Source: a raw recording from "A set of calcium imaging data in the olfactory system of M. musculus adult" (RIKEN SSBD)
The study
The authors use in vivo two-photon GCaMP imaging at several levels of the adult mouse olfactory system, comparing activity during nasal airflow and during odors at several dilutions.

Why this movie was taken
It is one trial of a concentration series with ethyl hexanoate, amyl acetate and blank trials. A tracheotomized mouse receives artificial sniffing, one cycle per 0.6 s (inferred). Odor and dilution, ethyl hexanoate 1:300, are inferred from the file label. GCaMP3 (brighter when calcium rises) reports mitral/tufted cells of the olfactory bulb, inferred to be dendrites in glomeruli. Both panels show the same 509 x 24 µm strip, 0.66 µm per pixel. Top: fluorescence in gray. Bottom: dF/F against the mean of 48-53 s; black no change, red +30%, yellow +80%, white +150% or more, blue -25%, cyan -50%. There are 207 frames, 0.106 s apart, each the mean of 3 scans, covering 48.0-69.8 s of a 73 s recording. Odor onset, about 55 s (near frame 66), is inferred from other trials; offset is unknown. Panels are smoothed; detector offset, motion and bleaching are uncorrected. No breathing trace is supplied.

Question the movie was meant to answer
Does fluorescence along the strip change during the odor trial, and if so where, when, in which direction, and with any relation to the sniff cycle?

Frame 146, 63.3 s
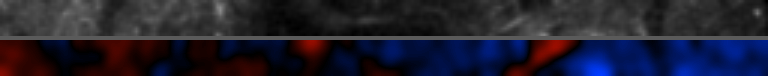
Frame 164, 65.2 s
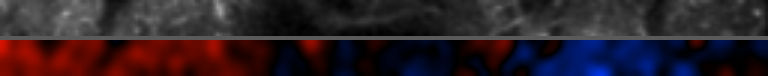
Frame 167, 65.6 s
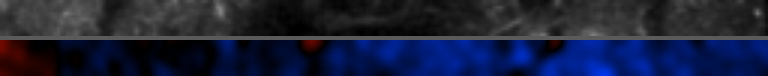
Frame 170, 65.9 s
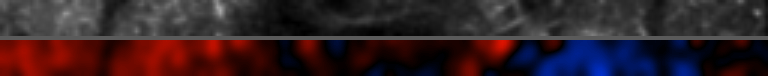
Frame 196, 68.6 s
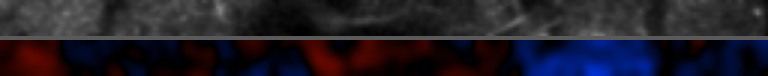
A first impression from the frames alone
Lasting local low after excitation, deepest where the odor response was strongest. Seen: after the collapse at 61.8-62.6 s the tuft stays about 10-14% below its pre-odor mean to the end of the movie, with half or less of its pre-odor sniff pulse. The spot with the largest dF/F during odor is also the deepest low (about 20-25% down at 63.3, 67.9 and 69.8 s). Tissue on both sides regains or exceeds baseline. Earlier notes: both weaker ethyl hexanoate trials show the same low and the blank-labelled trial does not. Inference: the matching maps suggest a history-dependent process within this channel, such as presynaptic depression or inhibition, receptor adaptation, or a calcium-driven afterhyperpolarization. Caveat: the pre-odor window contains this tuft's own slow swells, which raises its baseline slightly, and local bleaching or GCaMP effects would be strongest where signal is strongest.

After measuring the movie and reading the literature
An odor-driven glomerulus goes quiet to air afterwards
After about seven seconds of very strong odor excitation, a glomerulus of the mouse olfactory bulb responds only about a third to a half as much to each breath of plain air for at least seven seconds, seen in two glomeruli of one mouse, while less excited neighbours keep most of their response.

The cause was not tested: no terminal imaging, glutamate imaging or drug exists here. Two measurements also limit the claim. Across all 25 region-trials pulse loss does not grow with excitation (rho -0.11), and a suppressed neighbour briefly loses nearly half its pulse too.

Each glomerulus in this strip carries a small calcium pulse with every artificial sniff, even without odor. Ethyl hexanoate strongly excites one of them for about seven seconds. That glomerulus does not then return to its former state. Its fluorescence stays 9-12% below the pre-odor mean in the colour panel, 16-18% in its core, until the excerpt ends. The low survives every baseline tried and exceeds what the measured drift gives.

The more telling change is in the sniff pulse. In 4 of 4 region-trials that peaked above +100% (this tuft in three trials, and a second glomerulus under amyl acetate) the late pulse is 0.28-0.50 of its former size. In 0 of 21 others is it below 0.78. None of 40 pre-odor windows of the tuft falls below 0.5. In the two trials that did not excite the tuft, its late pulse is 1.01 and 1.62. The blank-labelled trial is not inert elsewhere, so it is a control for this tuft only. Its moderately excited tissue shows a short low and no lasting pulse loss.

Brightness falls less than the pulse (0.79-0.86 against 0.30-0.47), and both are back before later trials. This speaks against bleaching or a blood shadow, though not absolutely: dimming over a large undimmed background (66-75%) would fit. The fine pattern of the tuft changes slightly (0.93-0.95 against 0.99), so a small focus shift is not excluded.

The second claim, that the low is deepest where the odor response was strongest, is visible in the colour panel in 3 of 3 trials but says little about mechanism. The same core varies most before odor and dips deepest when amyl acetate merely suppresses the tuft. In the gray panel, without clipped pixels, the relation almost vanishes in this trial. Blur and unsubtracted offset contribute.

The post-odor level is close to that of the tuft when amyl acetate silences it. I infer that ongoing, air-driven activity is missing, rather than an extra undershoot. Adapted sensory neurons are the likeliest site: prolonged odor depresses later glomerular odor responses while nerve stimulation still works (PMC4585128). Local inhibition, afterhyperpolarization and lingering odor remain open.

What is left as new is the loss of the plain-air pulse within the excited glomerulus, in two glomeruli of one mouse. The probable source paper could not be read and its Figure 6 may show it.

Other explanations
1. Inhibition within the glomerulus (GABA-A/GABA-B, dopamine) outlasting the odor (about 20%). For: confined to the excited glomerulus. Untested.
2. Afterhyperpolarization of mitral/tufted dendrites (about 8%). For: strong calcium load. Against: at least 7 s long, level not clearly below the silent floor. Not excluded.
3. Lingering odor keeping the channel adapted (about 7% as sole cause). For: dendrites beside the tuft stay bright after 1:2700 and 1:8100. Against: the tuft signal collapses within about 1 s.
4. Bleaching or lasting GCaMP buffering (about 5%). Against: tuft/right brightness ratio before the three ethyl hexanoate trials is 1.486, 1.525, 1.549 and pulses return. For: pure dimming of the active part would fit if 66-75% of the displayed tuft light were undimmed background, which the movies cannot exclude. GCaMP3 nonlinearity at low calcium may exaggerate the pulse loss.
5. Blood-volume shadow (about 3%). Against: a shadow over everything scales pulse and level together; pulse 0.30-0.47, level 0.79-0.86.
6. Motion or focus (about 3%). Against: lateral shifts too small; fine pattern in the tuft still correlates 0.93-0.95 with pre-odor. For: pre-to-pre is 0.99, and the blank trial keeps 0.99, so a small pattern change occurs (activity or slight focus shift).
7. Baseline raised by swells (under 3% as full cause): median and 10th-percentile baselines keep the low.
Weights overlap slightly, since causes can combine.

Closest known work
PMC4585128 (nearest; passages read): GCaMP2 in mitral/tufted and some juxtaglomerular cells; after 30 s of odor, glomerular odor responses fall to about 70% at 1 min and recover by 6 min, nerve-stimulation responses spared, so attributed to the periphery. Same: lasting response loss at postsynaptic glomerular level. Left as new: loss of the plain-air sniff pulse and of the resting level within seconds, confined to the excited glomerulus.
PMC8059884 (passages read): suppressive mitral/tufted calcium signals nearly always accompany suppressed glutamate signals. Same: lost drive can explain a low. Differs: suppression during odor, not after excitation.
PMC13116878 (passages read): basal glomerular calcium depends on OSN firing and airflow; nostril plug cuts it to 0.78. Same: resting level is largely activity. Differs: awake, long time scale.
PMC7378796 (passages read): sniff-locked OSN and mitral/tufted signals; no post-odor loss in those passages.
PMC6597857 (passages read): inhalation-linked suppression; clean-air responses rare; no post-odor low in those passages.
PMC3578271 (passages read): OFF and inhibited juxtaglomerular responses, not this.
PMC4672005 (passages read): mitral/tufted adaptation with exposure, during odor.

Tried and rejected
Gray-panel pixel map at face value: rejected, core pixels clip at 255 during odor; the colour panel was decoded and the gray test repeated without clipped pixels. Map match as evidence of mechanism: rejected, pre-odor variability shows the same map, and adding a constant to F deepens the gray correlation from -0.19 to -0.51 in this trial. A graded rule 'more excitation, more loss': rejected over 25 region-trials (rho -0.11). Motion, bleaching, swell baseline: tested, insufficient. The 4.1% level threshold was not used for the count; pulse ratio was, because middle and left tissue also show lows without pulse loss. 'Tissue on both sides regains or exceeds baseline' is only roughly right: left glomeruli exceed it here, the right neighbour reaches it only at 68-70 s. Two scripts stopped on errors after printing usable results; missing parts redone in checks.
PROCESSING: 3-scan averaging and smoothing apply equally before and after odor, so they cannot create the drop. The colour panel's 4 um blur and unsubtracted offset shrink the percentages and help create the map match. The excerpt ends at 69.8 s, so 'lasting' means at least 7 s.

